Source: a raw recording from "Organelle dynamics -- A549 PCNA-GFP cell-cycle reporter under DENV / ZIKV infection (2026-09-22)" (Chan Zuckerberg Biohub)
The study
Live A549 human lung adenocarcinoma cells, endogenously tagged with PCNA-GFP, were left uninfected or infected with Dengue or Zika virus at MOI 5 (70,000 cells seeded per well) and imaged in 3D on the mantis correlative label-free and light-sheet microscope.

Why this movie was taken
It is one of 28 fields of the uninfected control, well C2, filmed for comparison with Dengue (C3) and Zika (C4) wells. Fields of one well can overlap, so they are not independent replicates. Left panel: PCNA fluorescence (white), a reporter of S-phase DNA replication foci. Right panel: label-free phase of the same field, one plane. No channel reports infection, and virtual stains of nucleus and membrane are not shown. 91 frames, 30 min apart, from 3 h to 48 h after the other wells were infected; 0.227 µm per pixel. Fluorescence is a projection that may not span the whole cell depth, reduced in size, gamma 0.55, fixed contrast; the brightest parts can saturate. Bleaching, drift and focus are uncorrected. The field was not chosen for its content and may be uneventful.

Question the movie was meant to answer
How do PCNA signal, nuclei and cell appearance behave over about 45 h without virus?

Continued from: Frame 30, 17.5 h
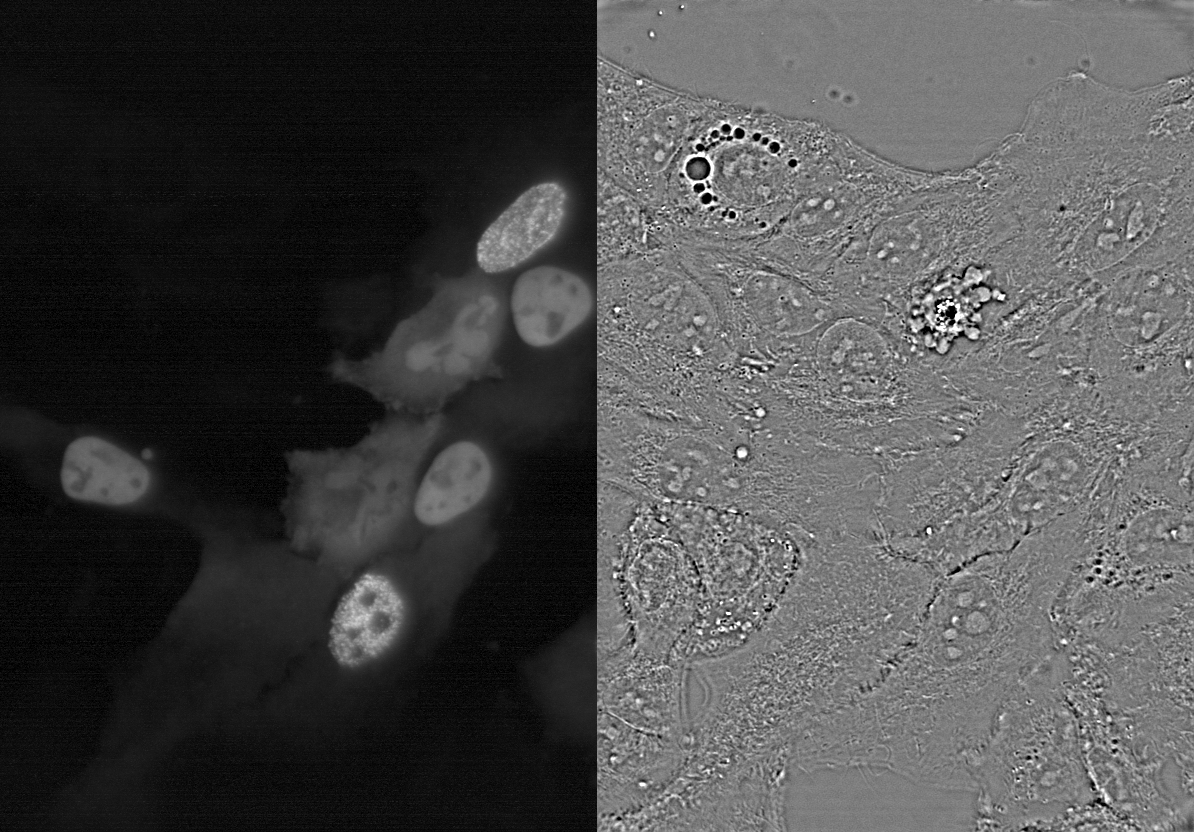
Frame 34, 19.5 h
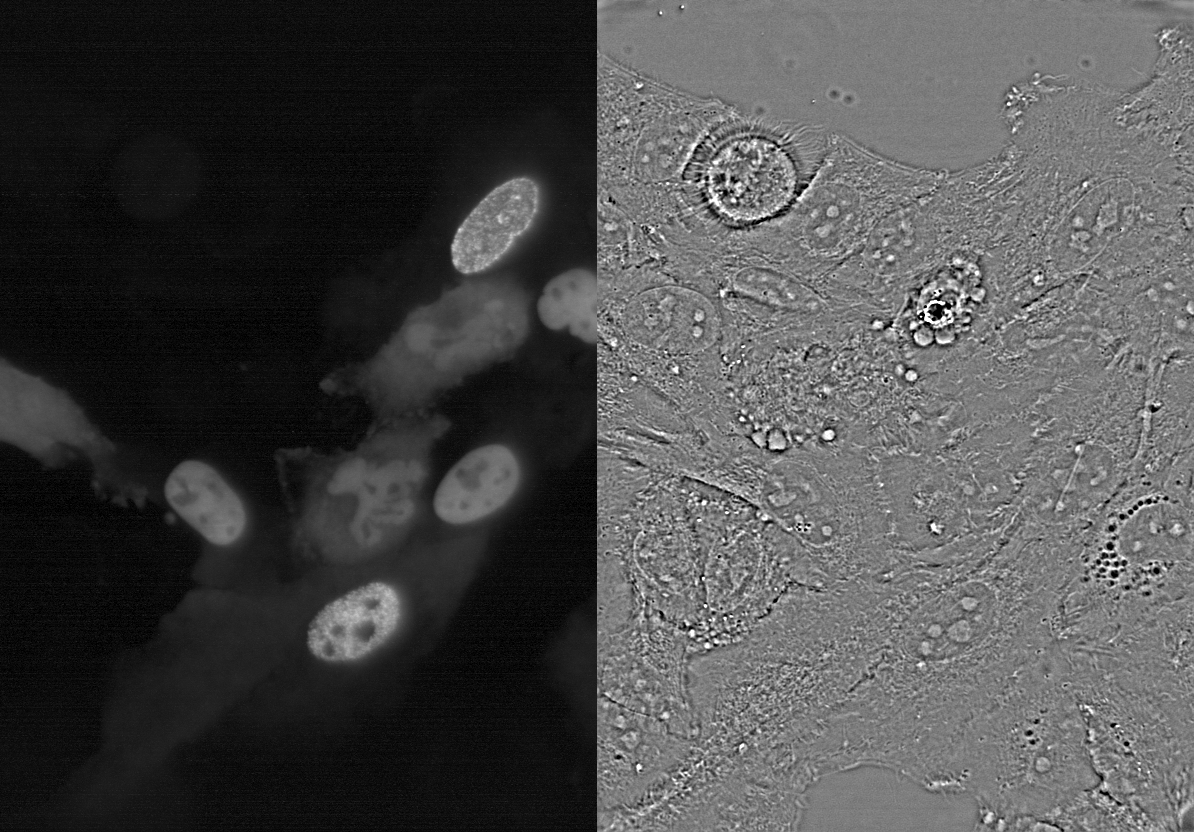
The folded nuclei of the central daughters can recover, which favours transient envelope rupture and repair over permanent import failure. The lower daughter had almost no nuclear PCNA enrichment at 17.5 h, but its lobed nucleus begins to stand out at 18.5 h and is clear by 19.0-19.5 h. The upper daughter, still moderately enriched at 18.0 h, loses most contrast at 18.5 h and then partly regains it. In other cells, cytoskeletal compression opens such ruptures and ESCRT machinery reseals them (PMC8657813); here, changing nuclear flattening could contribute.

The upper replicating nucleus gains a sharper, nearly continuous rim of foci, firming up mid-S about 9.5 h after onset. The lowest nucleus keeps crowded foci throughout its interior, consistent with early S.

A weakly labelled central cell retracts at 18.5 h, becomes a sphere on retraction fibres with a probable chromosome plate at 19.0 h, and gives way to a spreading, blebbed area at 19.5 h, so it probably divided. The droplet-rich cell then rounds with its droplets inside, probably entering mitosis, suggesting that its droplet load, whether lipid or fluid, has not stopped it cycling. A tagged cell with diffuse PCNA also extends into view at the left edge.

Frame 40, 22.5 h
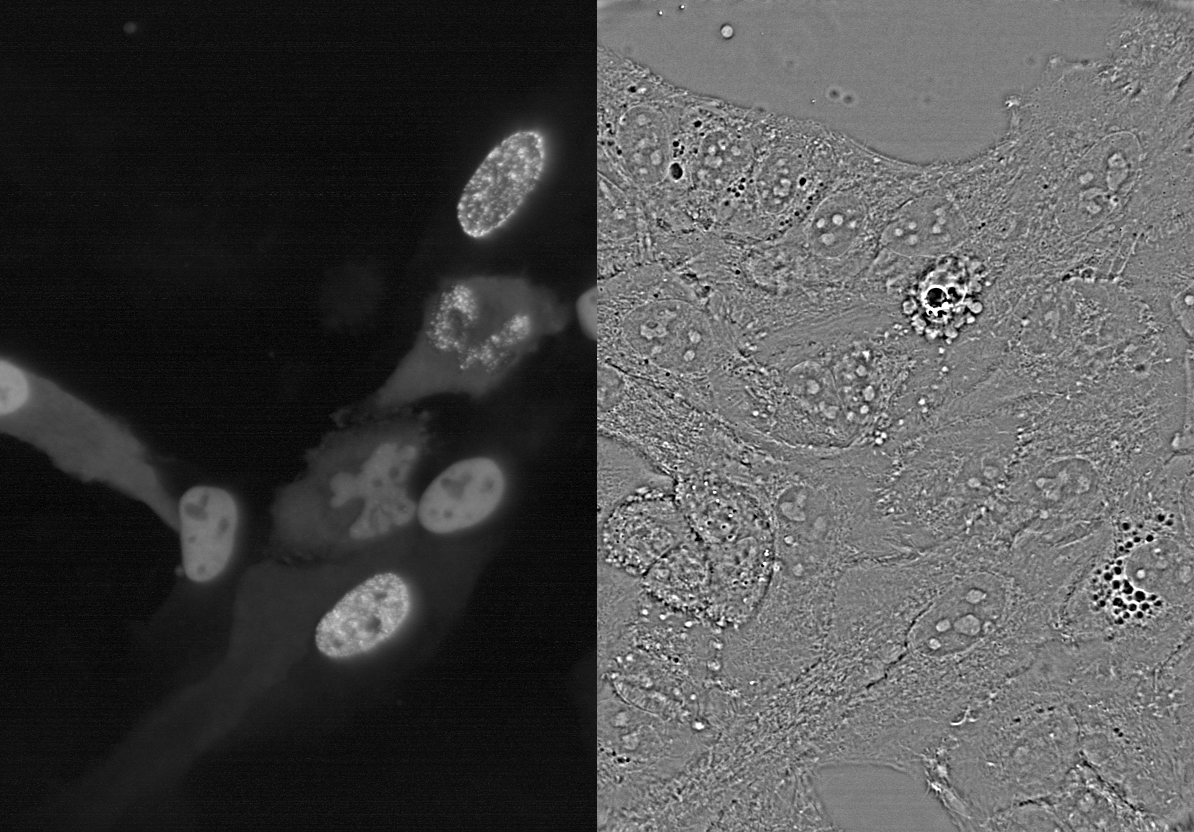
The upper central daughter enters S phase despite its folded, repeatedly leaky nucleus. PCNA foci are faint at 22.0 h and by 22.5 h fill the nuclear lobes while a cytoplasmic pool remains, giving a G1 of about 11.5 h after its birth near 10.5 h. The weak nuclear enrichment evidently leaves enough PCNA to load; DNA-damage repair could contribute, but so many foci better fit replication. Its sister regains contrast in a deeply lobed nucleus that has no foci yet. The smooth nuclei beside it also remain focus-free, as does the left-edge cell's nucleus, which comes into view at 22.0-22.5 h.

The uppermost nucleus, about 12.5 h into S, develops coarser, brighter clumps while keeping its rim, consistent with mid-to-late S. The lowest also becomes clumpier.

The droplet-rich cell probably divides by 20.0 h; droplets later lie beside neighbouring nuclei. Two nuclei now sit where the central cell rounded, strengthening that division. Two left-hand neighbours divide in succession: one is a sphere at 20.0-20.5 h and two joined bodies at 21.0 h; the other is a sphere at 21.5 h, pressed against the flattening first pair, and two rounded bodies at 22.0 h. All four daughters then flatten.

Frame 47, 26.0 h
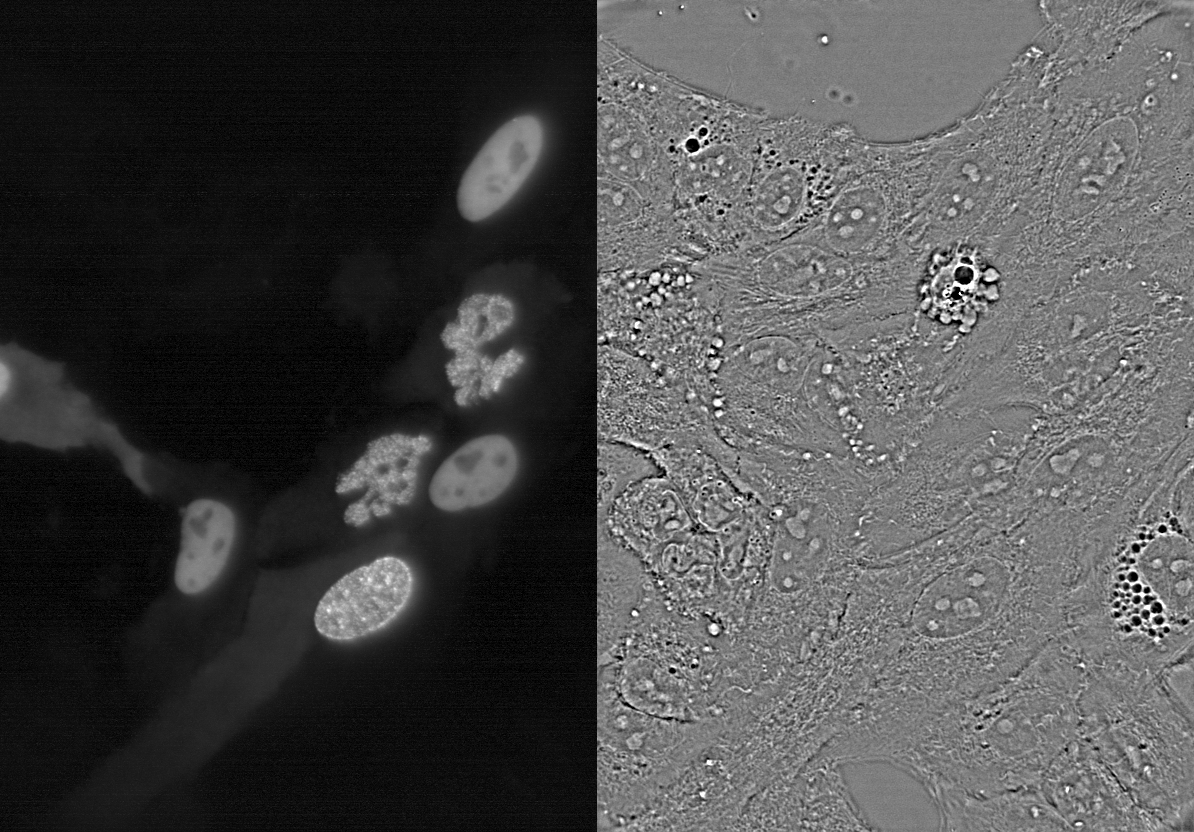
The second central daughter starts replicating too, so the sisters enter S phase almost together. Its lobed nucleus is smooth at 22.5 h but filled with foci by 23.0 h, about 12.5 h after birth and an hour behind its sister. Both then hold dense foci, and as their nuclei brighten the cytoplasmic pool fades. Chromatin loading and import through a better-sealed envelope probably both contribute. Their abnormal nuclear shape has not blocked the G1/S switch.

The uppermost cell finishes S phase: coarse late-type clumps peak around 23.5-24.0 h, and the nucleus is smooth by 25.0 h, so S lasted roughly 14-15 h and it is now in G2. The lowest nucleus gains a rim of foci by 26.0 h, suggesting mid-S about 9.5 h after onset. The smooth oval nuclei remain focus-free.

At the left edge, a weakly labelled cell retracts at 25.0 h, is a sphere on retraction fibres at 25.5 h, and is replaced by blebbed cell material at 26.0 h, probably a division.

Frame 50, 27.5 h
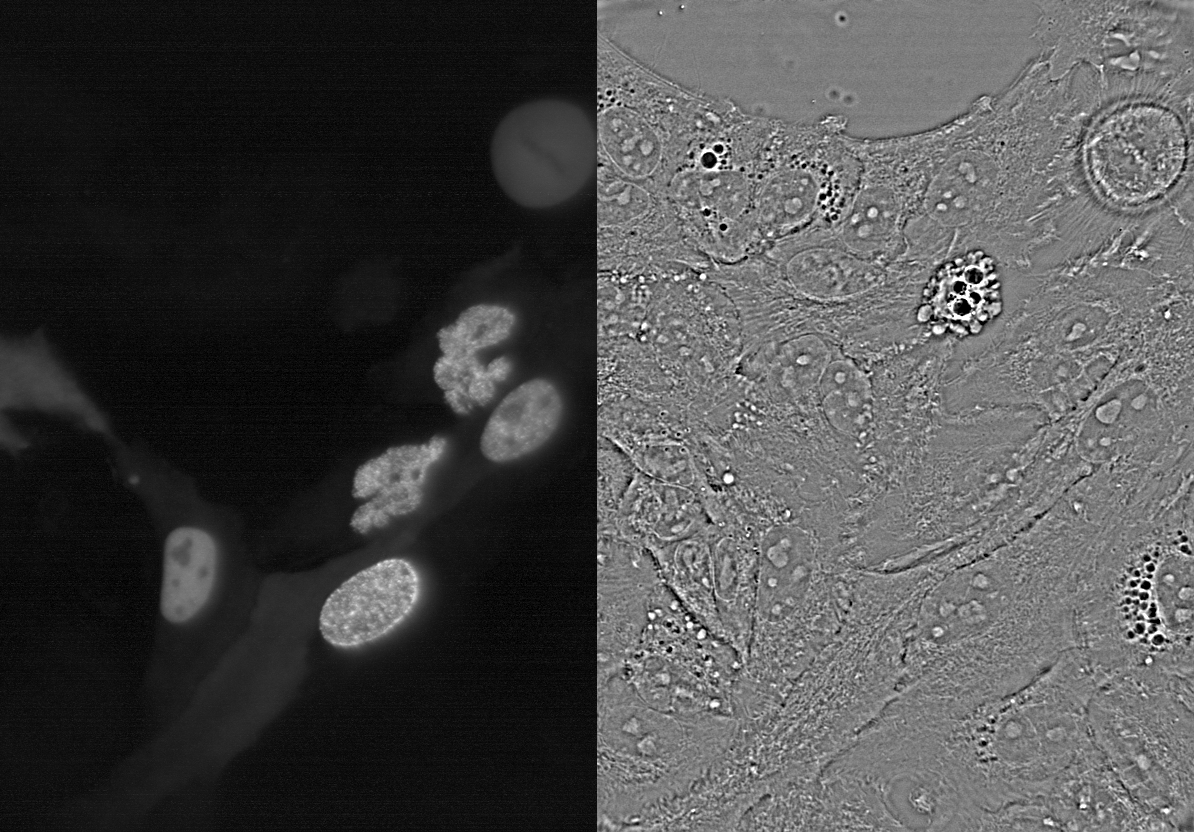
The uppermost cell enters mitosis, confirming that its smooth PCNA since 25.0 h marked G2, which lasted about 2-2.5 h. Its nucleolar gaps soften by 27.0 h, perhaps as nucleoli disassemble. By 27.5 h the envelope has broken down, PCNA has spread and dimmed through a sphere held by retraction fibres, and a narrow bar excludes it, visible in phase too: chromosomes already aligned at the metaphase plate. Rounding and alignment therefore took under about half an hour.

The smooth oval nucleus beside the central daughters starts S phase: it is diffuse at 27.0 h and filled with foci by 27.5 h. The left oval nucleus stays focus-free.

The lobed sisters' foci become finer and less contrasted about 5 h into S, as the uppermost cell's did at a similar stage, so this may be normal early-S progression, though focus could contribute. The lowest nucleus develops a sharper, nearly continuous rim, firming up mid-S about 11 h after onset.

Spreading neighbours nearly close the gap at the lower border.

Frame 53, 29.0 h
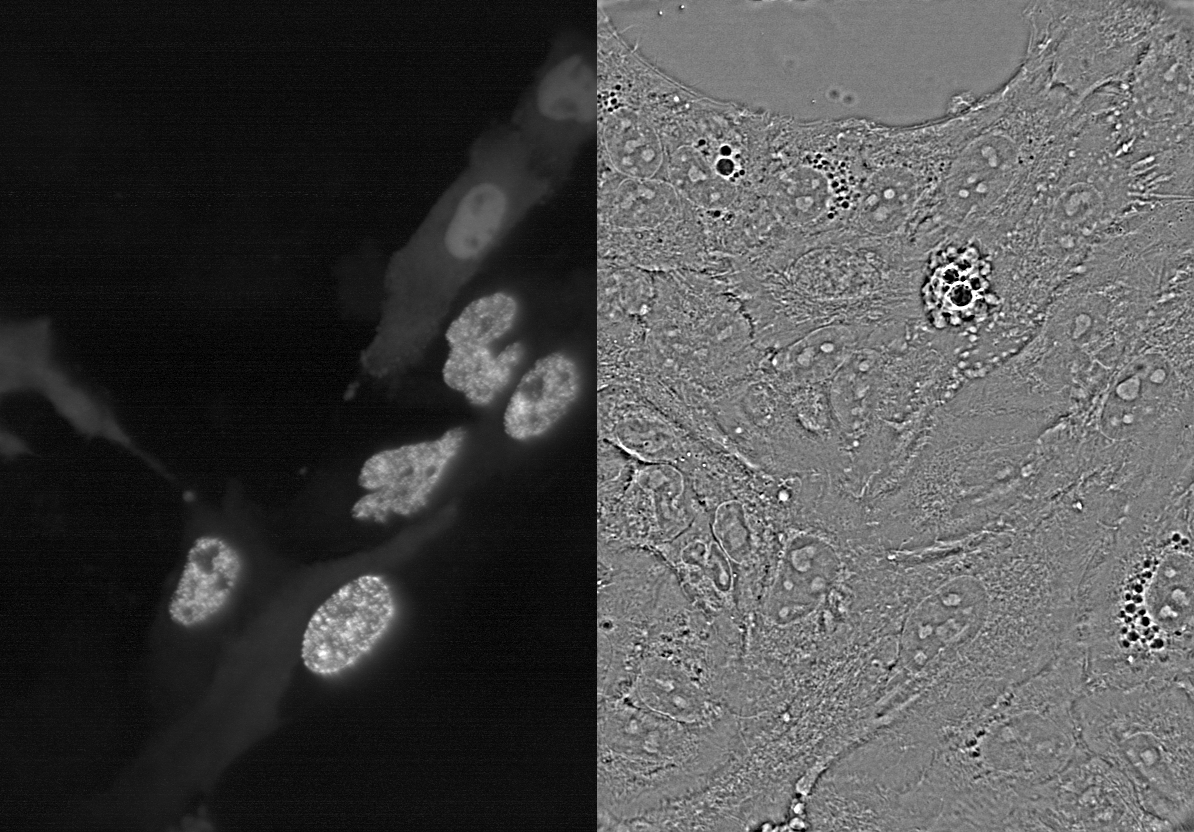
The uppermost cell completes division: between 27.5 and 28.0 h its aligned chromosomes separate, and two blebbed daughters appear, each already concentrating PCNA in a small nucleus. Anaphase, cleavage and enough envelope re-formation for import therefore fit within about half an hour. By 29.0 h the daughters are spreading along the gap between neighbours, with larger, smooth nuclei, nucleolar gaps and a substantial cytoplasmic PCNA pool, as expected for early G1.

The left oval nucleus starts S phase, switching from diffuse PCNA at 27.5 h to dense foci by 28.0 h, about half an hour after its oval counterpart. If these are the lower-left sisters born near 11 h, their G1 lasted roughly 16-17 h and, like the lobed pair, they stayed nearly synchronous, perhaps through inherited levels of cell-cycle regulators.

The lowest nucleus reorganises its foci into coarser, brighter clumps by 29.0 h, suggesting a shift from mid toward late S about 12.5 h after onset. The lobed sisters continue replicating without a clear pattern change.

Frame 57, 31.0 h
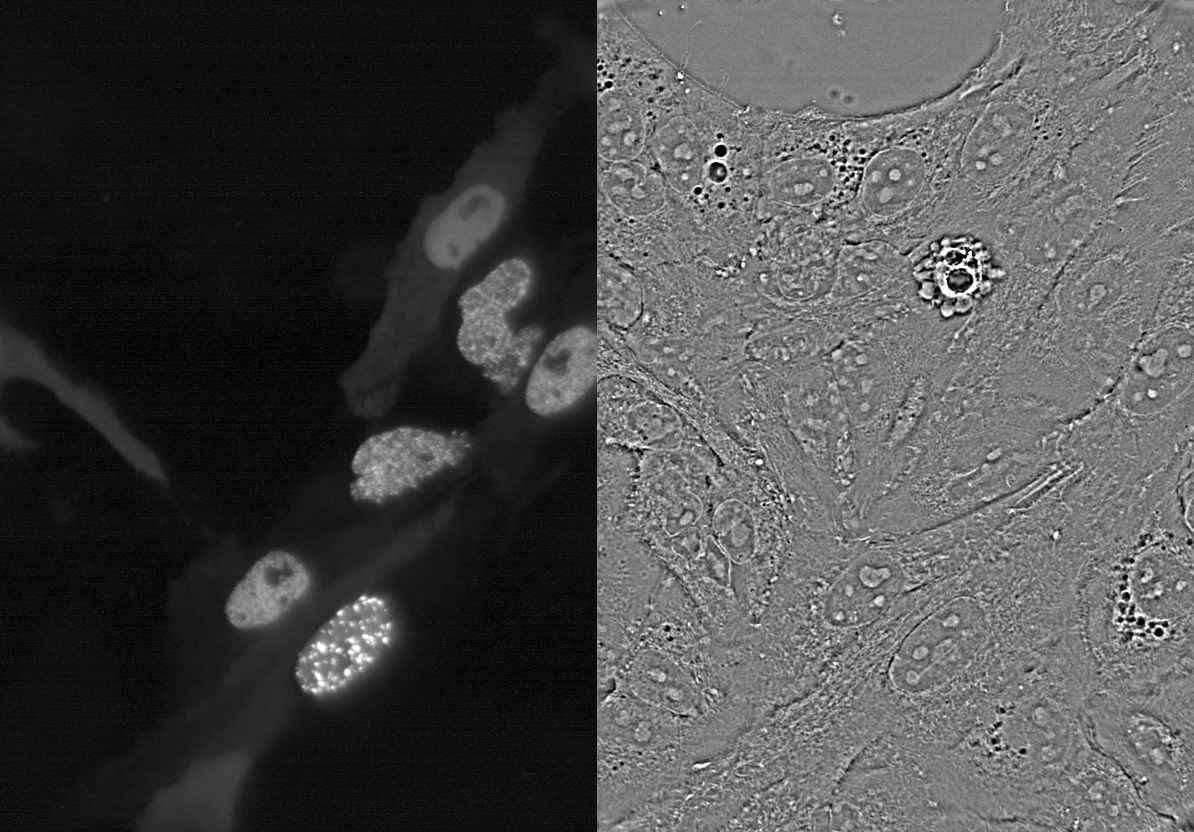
The lowest nucleus moves into late S phase. Its many foci resolve stepwise into fewer, larger, brighter clumps, well separated by 31.0 h, about 14.5 h after onset. PCNA has probably left most finished chromatin and is concentrated on clustered late-replicating, heterochromatin-rich domains. Earlier exits suggest the end of S is near.

The two smooth-edged oval nuclei change the other way: about 3 h into S, their dense foci become finer and fainter. The lobed sisters did the same, and the neighbouring late-S nucleus stays crisp, so this looks more like normal early-S progression than lost focus. By 31.0 h the sisters' foci are somewhat sharper again, especially in the thin, frayed lobes, perhaps an approach to mid-S at 8-9 h.

A weakly labelled cell beside the blebbed body is flat with mottled chromatin at 29.0 h, a sphere on retraction fibres with a metaphase plate at 29.5 h, and flattened by 30.0 h; two nuclei nearby at 31.0 h suggest it divided. The uppermost daughter still in view remains focus-free, as expected in G1.

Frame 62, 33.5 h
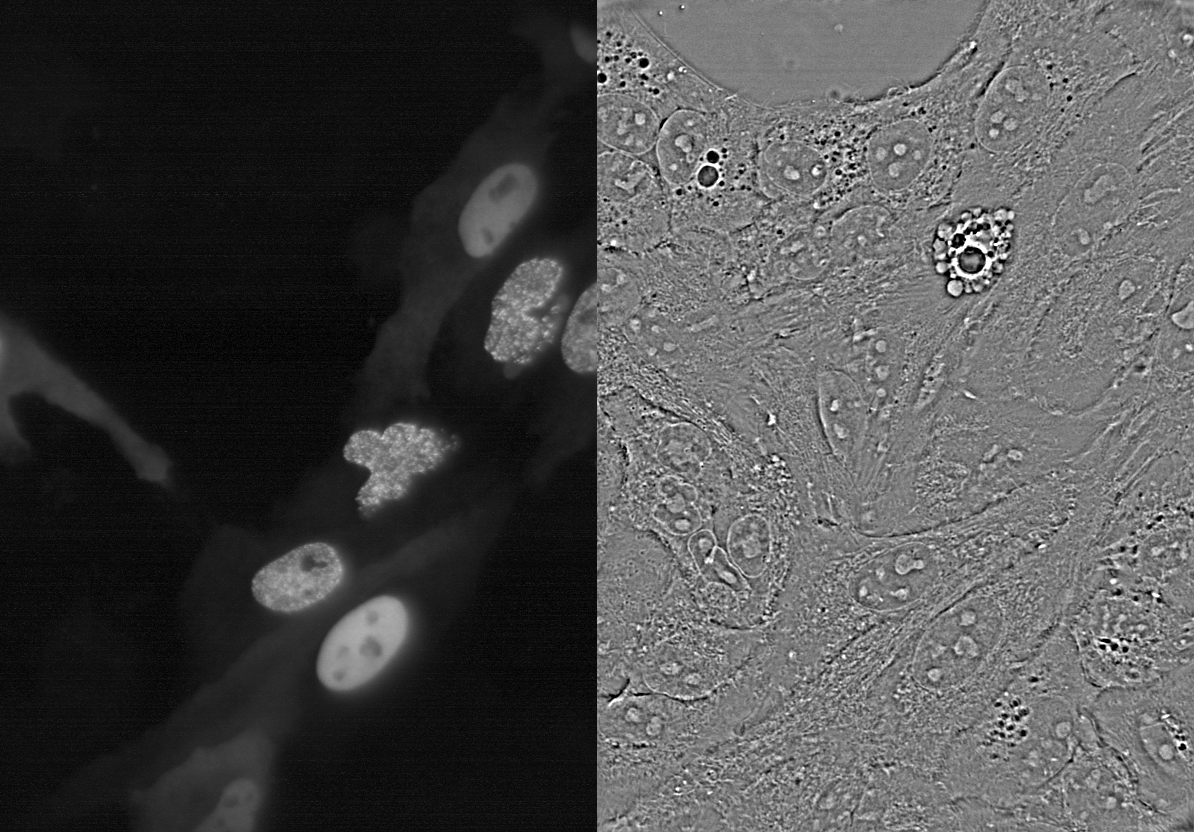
The lowest nucleus completes S phase and enters G2. Its PCNA is loaded in coarse late-type clumps at 31.0 h, but by 31.5 h it fills the nucleoplasm evenly, with only a few small foci left, several beside nucleoli, where late-replicating heterochromatin often lies. These are essentially gone by 32.0-32.5 h, so S lasted about 15-16 h, close to the uppermost cell. The switch again looks like unloading: the clumps vanish as the diffuse pool brightens.

The lobed sisters, 10.5-11 h into S, show sharper, more separate foci with some rim labelling, consistent with mid-S. The lower nucleus develops a deeper cleft. From 33.0 h the upper one bears a small, focus-free PCNA bulge, possibly a chromatin-poor nuclear bleb. The left oval nucleus also regains crisper foci about 6 h into S, while the uppermost daughter remains in G1. Another tagged cell has crept in at the lower border, and its nucleus, visible from about 32.0-32.5 h, is smooth, so it too is outside S phase.

A droplet-bearing cell at the right edge rounds on retraction fibres at 32.0 h, blebs at 32.5 h, then flattens by 33.0 h, so it probably divided.

